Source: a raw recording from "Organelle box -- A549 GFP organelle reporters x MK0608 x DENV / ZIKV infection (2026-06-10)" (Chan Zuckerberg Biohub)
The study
Live A549 human lung adenocarcinoma cells carrying one GFP organelle marker and one mCherry virus reporter are filmed with or without dengue or Zika virus, in MK-0608 (an inhibitor of viral genome replication) or DMSO vehicle.

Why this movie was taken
It is one of 16 fields of the Zika plus MK-0608 (30 uM) condition with this marker, collected for comparison with Zika plus DMSO and with uninfected wells with either treatment. Nobody chose it for what it shows. Top left: GFP-SEC61B (endoplasmic reticulum). Top right: label-free phase, one plane. Bottom left: mCherry pAL17, a ZIKV translocation sensor; from general knowledge, such sensors are ER-anchored and are designed to enter the nucleus when cut by the viral protease. Bottom right: merge, GFP green, mCherry magenta. Spinning-disk confocal, 0.352 µm per pixel. Only 3 frames, at 0, 6 and 12 h after the first; filming began a few hours after virus addition, dose not given. GFP is a maximum projection that may not span the whole cell depth. Gamma is 0.7, contrast is fixed, and bright parts can saturate. There is no bleaching, drift or focus correction; later out-of-focus frames were cut. Cells may move, divide or detach unseen between frames.

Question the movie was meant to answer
In virus-exposed cells given MK-0608, do sensor location, ER appearance or cell condition change over 12 h, and if so in which cells?

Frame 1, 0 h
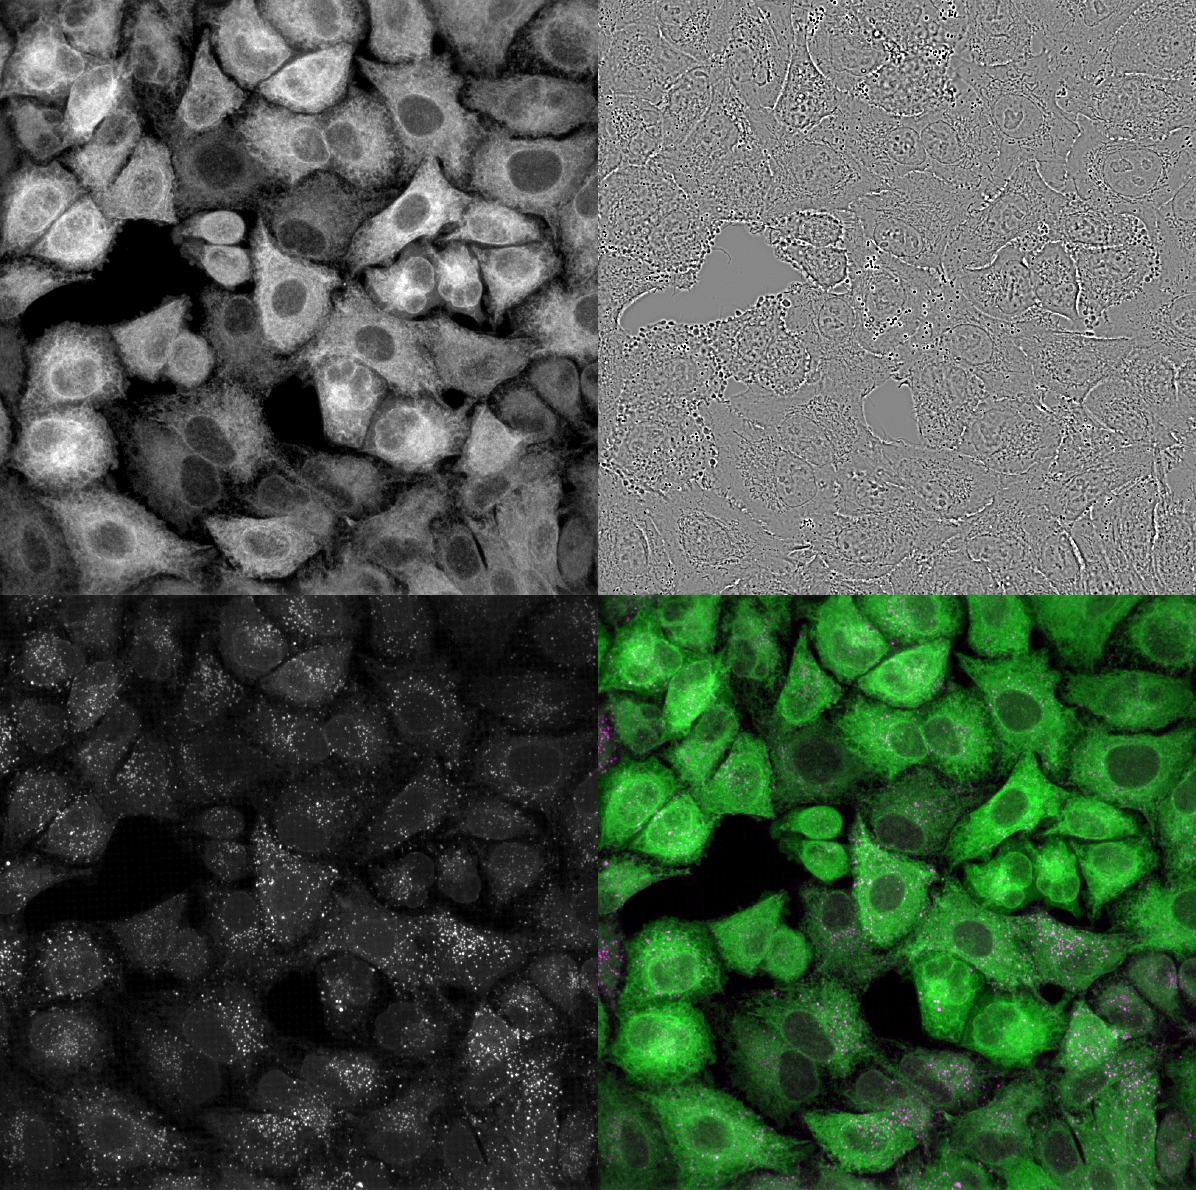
These A549 lung epithelial cells form a nearly confluent sheet and have been exposed to Zika virus for a few hours. SEC61B belongs to the translocon, the ER channel for new membrane and secreted proteins, so its GFP fusion outlines the ER. Zika uses the same membrane: its polyprotein is translated there, the viral NS2B-NS3 protease cuts it, and the RNA is copied in ER-derived pockets. MK-0608, a nucleoside analogue, should stop the viral polymerase but not entry or the first round of translation. The experiment therefore asks whether enough protease accumulates to release the sensor into nuclei, or to accompany ER remodelling or cell damage.

At this point the ER looks largely ordinary, a fine network reaching the cell edges and continuous with the nuclear envelope around darker nuclei. Several cells have lobed or multiple nuclei with dense ER packed between them; this could be existing variation in a cancer line, so it does not identify infection. The sensor is faint across the cytoplasm and in bright puncta, probably lysosomes holding degradation-resistant mCherry. No nucleus clearly stands out above its cytoplasm, so substantial cleavage is not evident, though which cells took up virus is unknown. Most cells are spread and attached, bordering two bare gaps.

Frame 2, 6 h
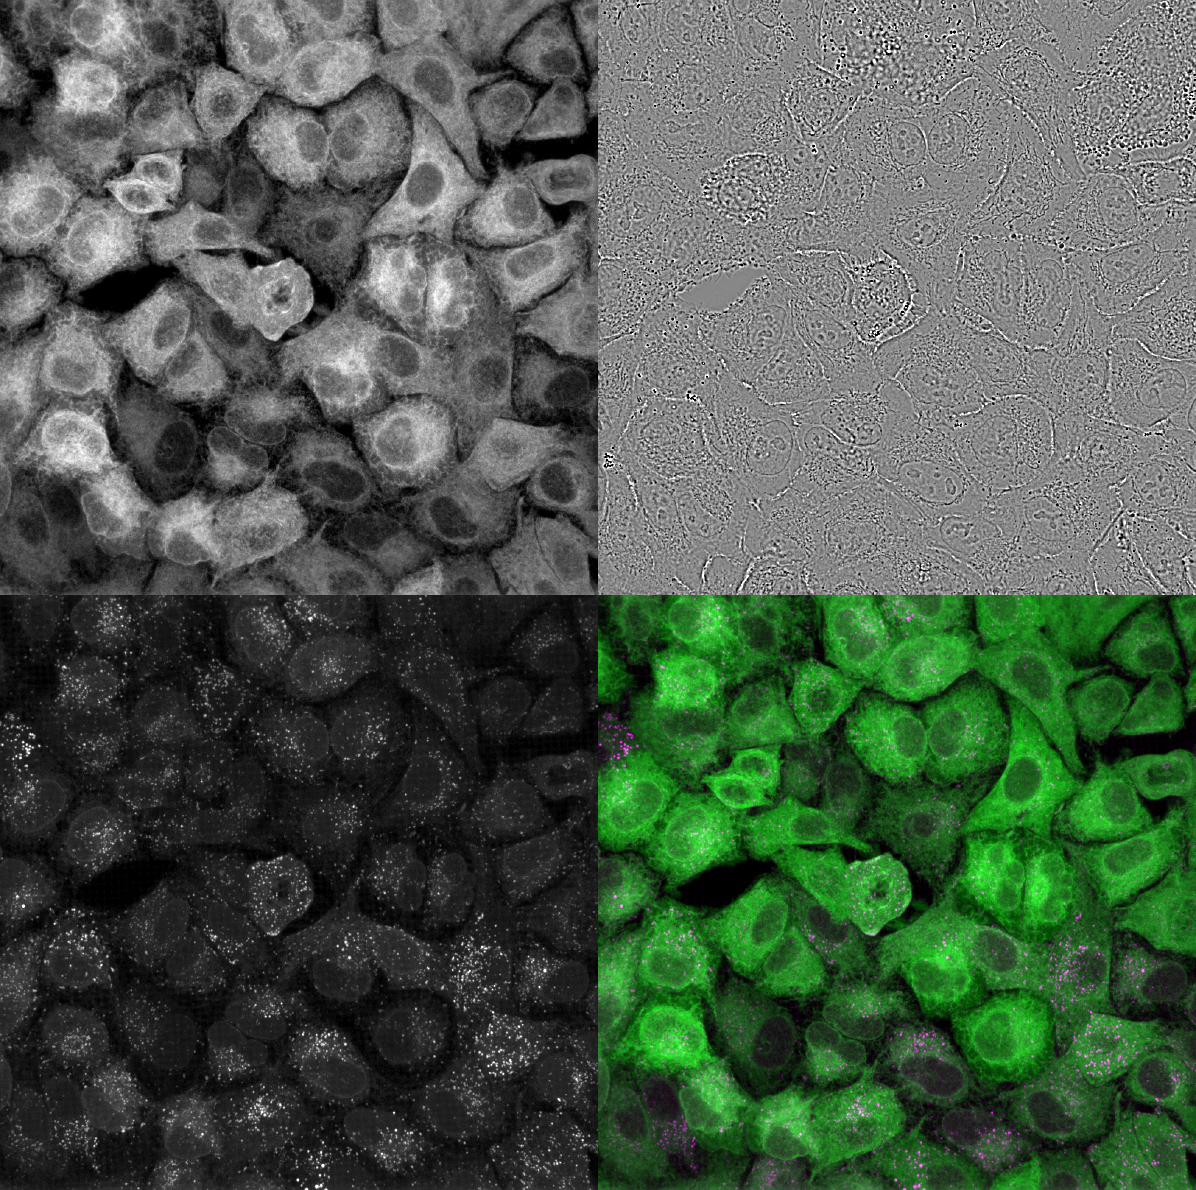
The sheet is still behaving like living epithelium: cells have migrated and spread into the bare areas, cutting the larger gap from about 1,300 to 300 square micrometres and essentially closing the smaller one. Motility and adhesion therefore persist in virus plus MK-0608, with no widespread detachment.

At least one cell, at the edge of the field, is probably dividing: its ER and sensor are cleared from an elongated central zone, as expected around condensed chromosomes, and a new gap lies beside it, probably because it pulled back while rounding. A second compact, refractile cell beside the closing gap has bright ER and sensor around an irregular dark centre. It may be entering mitosis too, or contracting from stress; its thickness alone could raise both signals.

SEC61B still marks a fine ER network and clear nuclear rims in most cells. The neighbouring pair with lobed nuclei kept its dense ER between the lobes while spreading more broadly, so that feature is stable over 6 h.

The sensor remains cytoplasmic and punctate, with no clearly filled nuclei. In a Zika field given only vehicle, several nuclei are already filled at this time, so the simplest reading is that MK-0608 is holding protease down, although fewer infected cells here could look the same.

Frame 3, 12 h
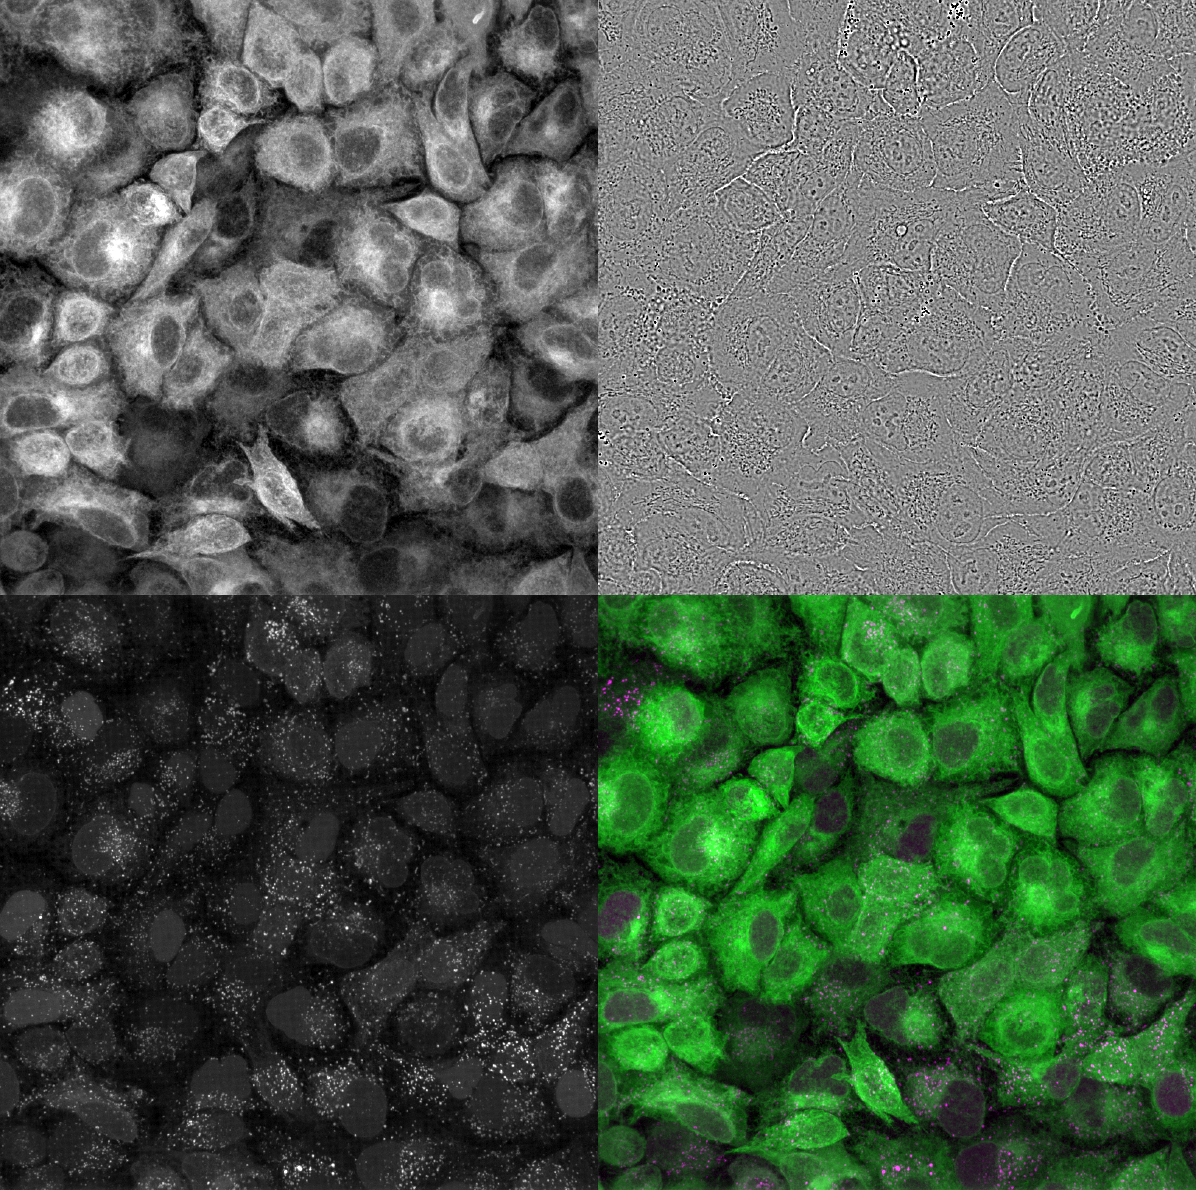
The sensor has now moved into the nuclei of many cells: about twenty smooth ovals of mCherry stand out above their own cytoplasm, the strongest two to three and a half times brighter, where at 6 h nuclei were hardly brighter than their surroundings. NS2B-NS3 cleavage should produce this, and uninfected cells given MK-0608 show no such wave over the same 12 h, so viral protease is probably active despite the drug, made from incoming genomes or after incomplete inhibition. Nuclear filling is uneven, strong in some cells and faint or absent in neighbours, which could reflect different viral doses, timing or sensor levels.

SEC61B still forms a network and nuclear rims, but in at least six cells a dense ER patch now lies beside a sensor-filled nucleus, and some of these nuclei are indented. In other Zika-infected cells the ER gathers next to the nucleus into main replication compartments [PMC10754076], and the vehicle-treated Zika field shows brighter, more compact patches beside filled nuclei. These patches may be a weaker form of that, though lobed cells had broader dense ER earlier without nuclear sensor.

The sheet has closed its gaps without widespread detachment. Two adjoining cells with large sensor puncta lie near the compact cell's former place, possibly its daughters, and other pairs of small, similar cells suggest continued division, though none was seen to complete.

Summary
A549 cells supply the ER membrane on which Zika translates its polyprotein, and NS2B-NS3 cuts that polyprotein. The sensor is designed to stay on the ER until this protease releases its mCherry into the nucleus. MK-0608 should block genome copying, but not translation of genomes that have already entered. At 0 h SEC61B marked an ordinary ER network and nuclear rims, while the sensor was faintly cytoplasmic and in puncta. At 6 h no nucleus was clearly filled; the cells had spread into the bare gaps, one edge cell was probably in mitosis, and one compact cell was either dividing or stressed. By 12 h about twenty nuclei held smooth mCherry above their own cytoplasm, while neighbours remained weak or unfilled. Release therefore became visible between 6 and 12 h, consistent with viral protease activity despite the drug. The ER kept its network and rims, but dense patches lay beside at least six filled nuclei, and the sheet closed its gaps without widespread detachment.

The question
The movie and its comparison fields answer this largely, though with few fields. Sensor location changes: nuclei are not clearly filled at 0 and 6 h, but many are at 12 h, unevenly across the sheet. Two uninfected MK-0608 fields show no such wave over 12 h; a rare cell with a bright nucleus there already had it at the start and is bright throughout. Virus is therefore the likely cause, rather than the drug or time in culture. In a Zika field given only vehicle, filling is already visible at 6 h and at 12 h the filled nuclei are much brighter, so MK-0608 appears to delay and weaken protease activity without abolishing it. ER appearance changes in a minority of cells, as perinuclear patches milder than in that vehicle field. Condition stays good, with spreading and probable division. An infection marker, more fields and shorter intervals are needed to measure the delay and to follow single cells.

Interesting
1. Sensor release comes late rather than never. With a similar sensor in untreated A549 cells, nuclear signal first appeared 8 to 9.5 h after infection [PMC5850402]. In another field of this drug-treated well, filling is slight at 12 h and widespread at 18 h, so protease effects go on building. Incomplete polymerase block would do this, but so would slow cleavage by protease from the first genomes. Moderate confidence in the delay, low in the cause. Viral RNA measurements and a higher drug dose would distinguish them.

2. In at least six cells at 12 h, a dense ER patch lies beside a sensor-filled nucleus, some of them indented. Main replication compartments form there in Zika infection and rise together with viral RNA [PMC10754076], so patches under MK-0608 may mean some RNA copying escapes, or that viral proteins alone gather ER. Indented nuclei with diffuse ER beside them also occur in uninfected cells. Moderate confidence that the compact patches are viral. NS3, NS4B and double-stranded RNA staining would test it.

3. Bright sensor puncta persist beside filled nuclei and are as common in uninfected cells, so they do not report infection. They may be mCherry already in lysosomes, separate from the cleavable ER pool. Moderate confidence that the pools differ, low that the puncta are lysosomal. A lysosome dye and a cleavage-resistant sensor would test both ideas.

